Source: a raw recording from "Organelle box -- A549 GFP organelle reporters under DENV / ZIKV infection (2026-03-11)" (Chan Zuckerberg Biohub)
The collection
Live A549 human lung adenocarcinoma cells, each well carrying one GFP-tagged organelle marker, were imaged in 3D every 6 h on a spinning-disk confocal, uninfected (two replicate wells) or infected with Dengue or Zika virus. For this marker there are 17 uninfected fields (wells A6, B6), 9 Dengue (C6) and 9 Zika (D6).

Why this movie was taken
It is one uninfected control field from well A6, for comparison with the infected wells. Left panel: GFP-tagged GOLGA2, a Golgi apparatus marker, as a maximum projection that may not span the cells' whole depth; it is shown with gamma 0.7, and the brightest parts can saturate. Right panel: label-free phase of the same field, one plane. Both are grey. Scale 0.353 µm per pixel. There are only 4 frames, at 0, 6, 12 and 18 h after the first; in the infected wells filming began a few hours after virus was added. Cells can move, divide or detach unseen between frames. No correction for bleaching, drift or focus was added. The archive's virtual-stain nucleus and membrane channels are not shown. Fields of one well may overlap and are not independent replicates.

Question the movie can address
How do the distribution and brightness of the Golgi marker, and the shape and number of cells, compare across 18 h without virus?

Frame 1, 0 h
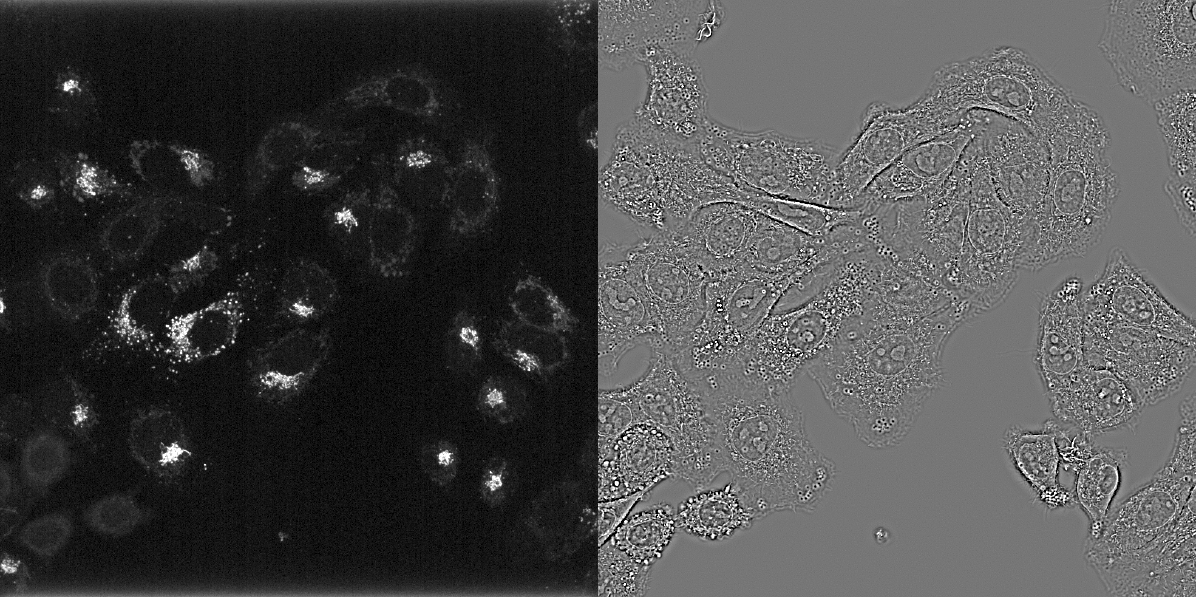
These A549 lung epithelial cells carry GFP on GOLGA2 (GM130), a matrix protein on the cytoplasmic face of the cis-Golgi. From other work, GM130 helps tether vesicles arriving from the ER and link stacks into a ribbon, while dynein gathers the Golgi along microtubules near the centrosome, usually beside the nucleus. Dengue and Zika particles assemble in the ER and are matured by furin in the trans-Golgi (PMC7902656), so this virus-free field tests how much the organelle and cell population vary over 18 h on their own.

At the start, most cells form spread, flattened islands that cover about 65% of the substrate. Nuclei show distinct nucleoli, with no clear mitotic figure, although two narrow, thick cells facing each other beside the smaller island may be recent daughters. In most strongly labelled cells, GOLGA2 sits in one compact cluster beside the nucleus, with short tubules in some, as expected of an intact interphase ribbon. Two neighbours in the central island differ: their marker is broken into many bright puncta curving around the nucleus and reaching into the cytoplasm, and their cytoplasm is already coarsely granular. Another flat cell at the field's edge also carries scattered, dimmer puncta. Fragmented Golgi therefore occurs without virus, perhaps through stress, recent division or high tag expression. Other cells show only a faint perinuclear network or diffuse haze, probably low expression, mislocalised tag or autofluorescence, so lack of a bright cluster need not mean lack of a Golgi.

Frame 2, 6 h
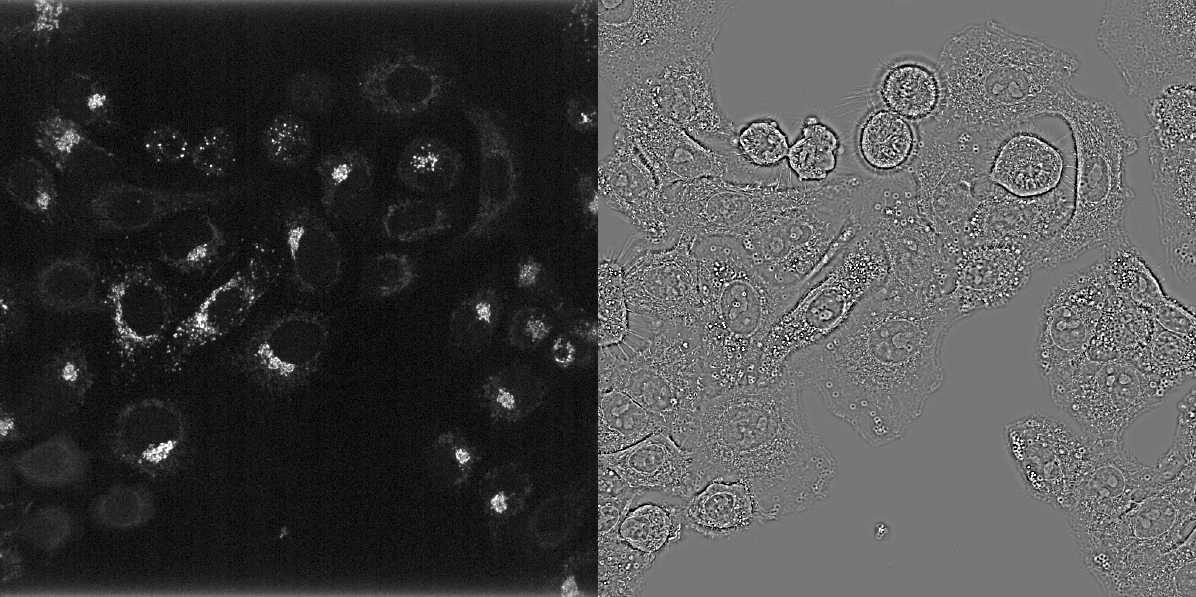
Several cells in the upper part of the main island have entered or are completing division, and their Golgi has been taken apart with them. They have rounded up on thin retraction fibres. In one touching pair, probably daughters in late division, both cells carry scattered GOLGA2 puncta instead of a perinuclear cluster. From other work, phosphorylation of GRASP65 helps unlink the ribbon in G2, and CDK1 then disperses the stacks once mitosis begins (PMC10941482), so that daughters can share them. In a second rounded pair, only one cell has clear puncta and the other a faint haze, so these are probably two separate mitotic cells with unequal tag expression. A fifth cell, only partly rounded but the widest at about 24 µm, is probably just entering mitosis: rod-like bodies resembling condensed chromosomes lie to one side of a radial array, and its marker is a loosened cluster near the array's centre, not yet scattered. These five cells thus appear to hold successive stages of Golgi breakdown.

In the smaller island, two large cells whose marker spread around their nuclei have given way to about four smaller cells, most with tighter marker, probably through unseen divisions. Coverage has risen to about 71% as cells spread.

The two neighbours with fragmented Golgi remain flat, with intact nuclei and dispersed puncta after 6 h, and the edge cell also stays punctate. Because ribbons usually reform soon after mitosis, recent division is now a weaker explanation. Most other ribbons stay compact.

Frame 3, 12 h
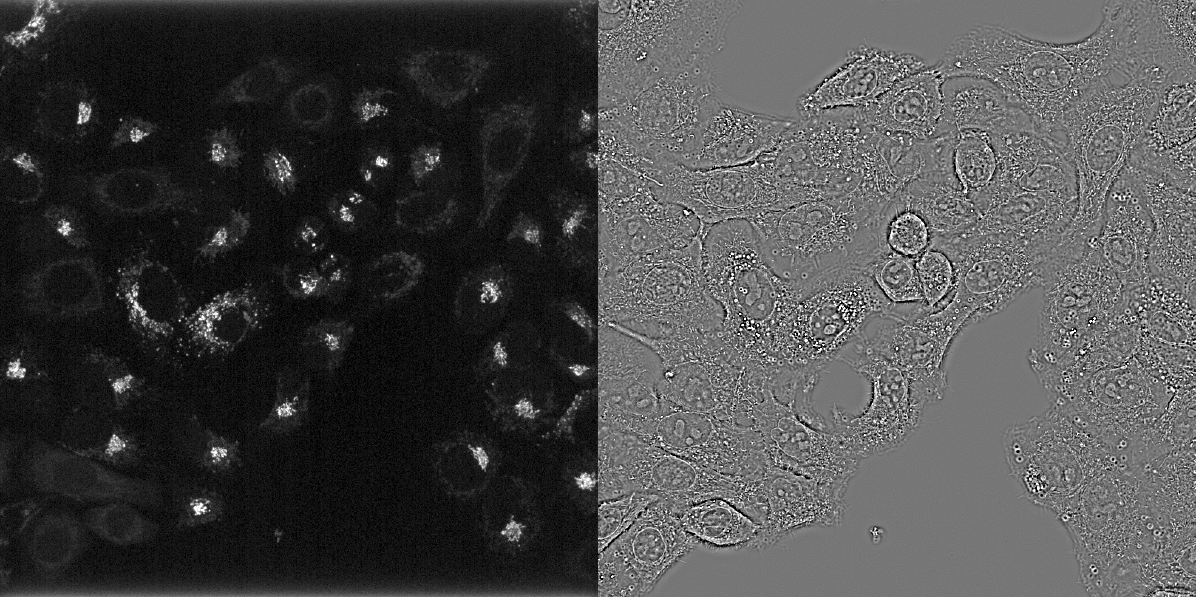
The cells rounded at 6 h have left mitosis and rebuilt their Golgi. Flat cells now occupy the upper island, and compact GOLGA2 clusters sit where there had been scattered puncta. This fits reversal of mitotic phosphorylation, with dynein regathering fragments into ribbons. Two neighbouring faint cells lie where the faint rounded cell was, probably its daughters. That supports two separate mitotic cells with unequal expression, and suggests low tag signal is inherited.

Three newly rounded cells in the central island show that division continues. In the touching two, probably daughters, one already has a clear nucleus and a single large GOLGA2 clump, while the other still has a smaller clump with stray puncta; the third holds a loose clump. These look like different degrees of reassembly. Beside them, a partly rounded cell and a flat neighbour each appear to hold marker in two separate clumps, perhaps ribbons not yet fused after division. Two large central-island cells have apparently been replaced by smaller ones with compact clusters, probably through unseen divisions. Bright clusters outside the fragmented pair have risen from about 21 to about 36, though split clumps inflate that figure, and cells now cover about 79% of the substrate, with the islands joining along one side.

The two fragmented neighbours remain flat, with dispersed puncta and no sign of ribbon recovery, and the edge cell still shows puncta. The pair's fragmentation is therefore stable over 12 h rather than a mitotic phase, though its cause remains unknown.

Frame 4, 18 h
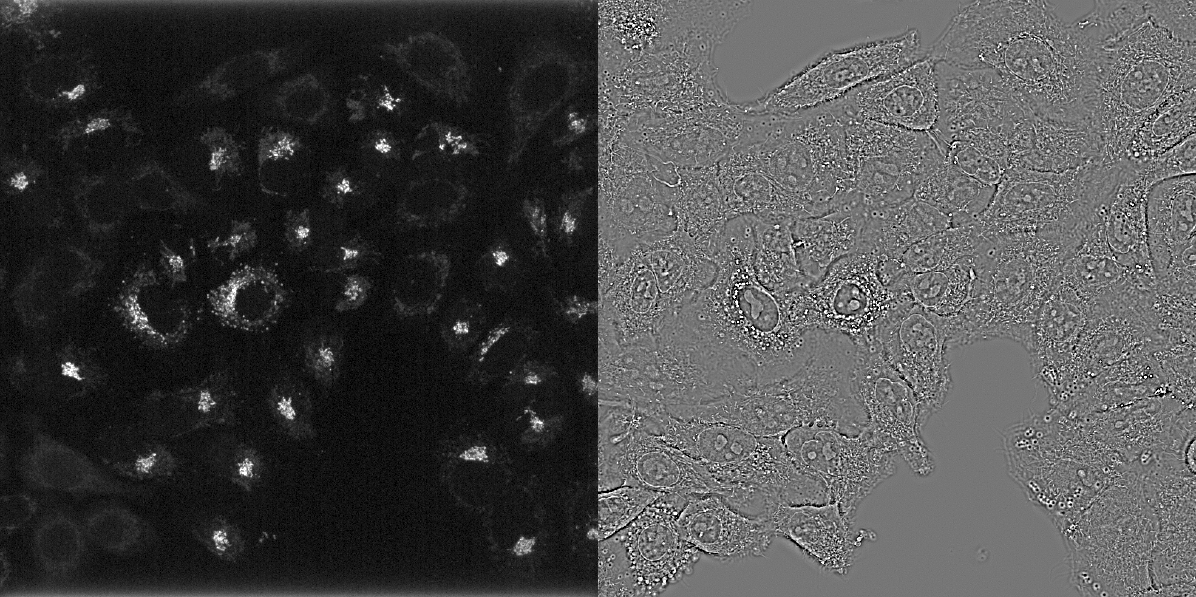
The three rounded central cells have completed or left division: flat cells now occupy that area, and several compact GOLGA2 clusters sit where rounded cells held separate clumps. This supports the earlier reading of reassembly, although individual daughters cannot be matched with certainty across 6 h. Beside the fragmented pair, two faintly labelled cells have each been replaced by two faint neighbours, one couple with small, closely apposed nuclei, so weakly tagged cells are probably dividing too and passing on their low signal. The islands have spread to about 85% of the substrate and joined across more of the gap, probably through both division and migration.

The two fragmented neighbours still have not recovered a ribbon. In one, puncta lie most of the way around the nucleus, densest on one side, and the outlying puncta it had at 0 and 6 h have drawn inward without forming a single cluster. Its marker is also dimmer than at 0 h. The coarse granules both cells carried from the start are now more crowded around the nucleus, and neither has visibly divided in 18 h while neighbours have. That fits a chronically altered, perhaps stressed state, but not proven death or arrest.

Faint cells remain faint, and most ribbons stay compact. Individual clusters are smaller than at 0 h but only about 10% less bright for their area, as expected if dividing cells share their Golgi, although bleaching could contribute. Without virus, marked dispersal was thus brief, around division, or long-lasting in a few flat cells: this pair, and more dimly an edge cell that was punctate until 12 h.

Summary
GOLGA2 (GM130) marks the cis-Golgi. From other work, it helps link stacks into a ribbon that dynein holds near the nucleus; the ribbon is unlinked in G2 and its stacks dispersed in mitosis so that daughters can share them. At 0 h most bright cells hold one compact juxtanuclear cluster, while two central neighbours and an edge cell have dispersed puncta and other cells only faint signal. At 6 h five upper-island cells are rounded or partly rounded. Three carry scattered puncta, one is faint and one, probably entering mitosis, keeps a loosened cluster. Two large cells of the smaller island have given way to about four. By 12 h flat cells with compact clusters occupy the upper region, as expected if ribbons had reassembled. Three newly rounded central cells hold clumped marker, two cells beside them appear to hold two clumps each, and two large cells have apparently been replaced by smaller ones, probably through unseen divisions. By 18 h the rounded trio is gone, flat cells with compact clusters fill its place, and two faint cells have each become two. The islands have spread and partly joined. The two central neighbours stay dispersed throughout, although one draws its puncta in around the nucleus.

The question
The movie answers this partly. Without virus, the Golgi marker stays mostly as compact juxtanuclear clusters in all four frames. It is dispersed in rounded cells at 6 h, clumped in rounded cells at 12 h, persistently dispersed in one flat pair, and more dimly so in an edge cell until 12 h. Brightness varies strongly between cells. The median signal per bright cluster outside the pair fell by roughly 30%, mostly because clusters became smaller; brightness per area fell only about 10%. Sharing at division would do this, but saturation, the gamma setting, possibly partial depth and uncorrected bleaching or focus prevent a firm claim. Bright clusters rose from about 21 at 0 and 6 h to about 36 at 12 h and 32 at 18 h, an approximate guide to cell number because faint cells are missed and split clumps counted twice. Covered substrate rose steadily: about 65, 71, 79 and 85%. Rounding supports division, and spreading and migration contribute. Individual lineages are uncertain. One control field cannot show how infected cells differ.

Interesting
1. Two neighbouring cells keep a fragmented Golgi for 18 h, without visible division. Their cytoplasm is coarsely granular from the start, and the granules crowd toward the nucleus by 18 h. This could reflect stress, high tag expression, microtubule loss or DNA damage, both of which disperse the Golgi in other work (PMC4595774), or sister cells sharing one fault. Persistence is clear at these four times; the cause is unknown. No equally bright, lasting pair was evident by eye in three other uninfected fields, so it seems uncommon. Co-staining for giantin, TGN46, tubulin and stress, DNA-damage or senescence markers, with untagged cells as controls, would separate these.

2. Faint GOLGA2 signal seems to persist through division: a faint rounded cell at 6 h is followed by two faint neighbours at 12 h, and two more faint cells each give way to two between 12 and 18 h. Inherited low tag expression or silencing is likely, with moderate confidence because division itself was unseen. Sorting faint cells, imaging every few minutes and antibody staining for total GM130 would test this.

3. Rounded cells are grouped, in the upper island at 6 h and centrally at 12 h. Sister cells may retain similar cell-cycle timing, or this may be chance. Confidence is low. Lineage tracking with a FUCCI reporter across many fields would tell.

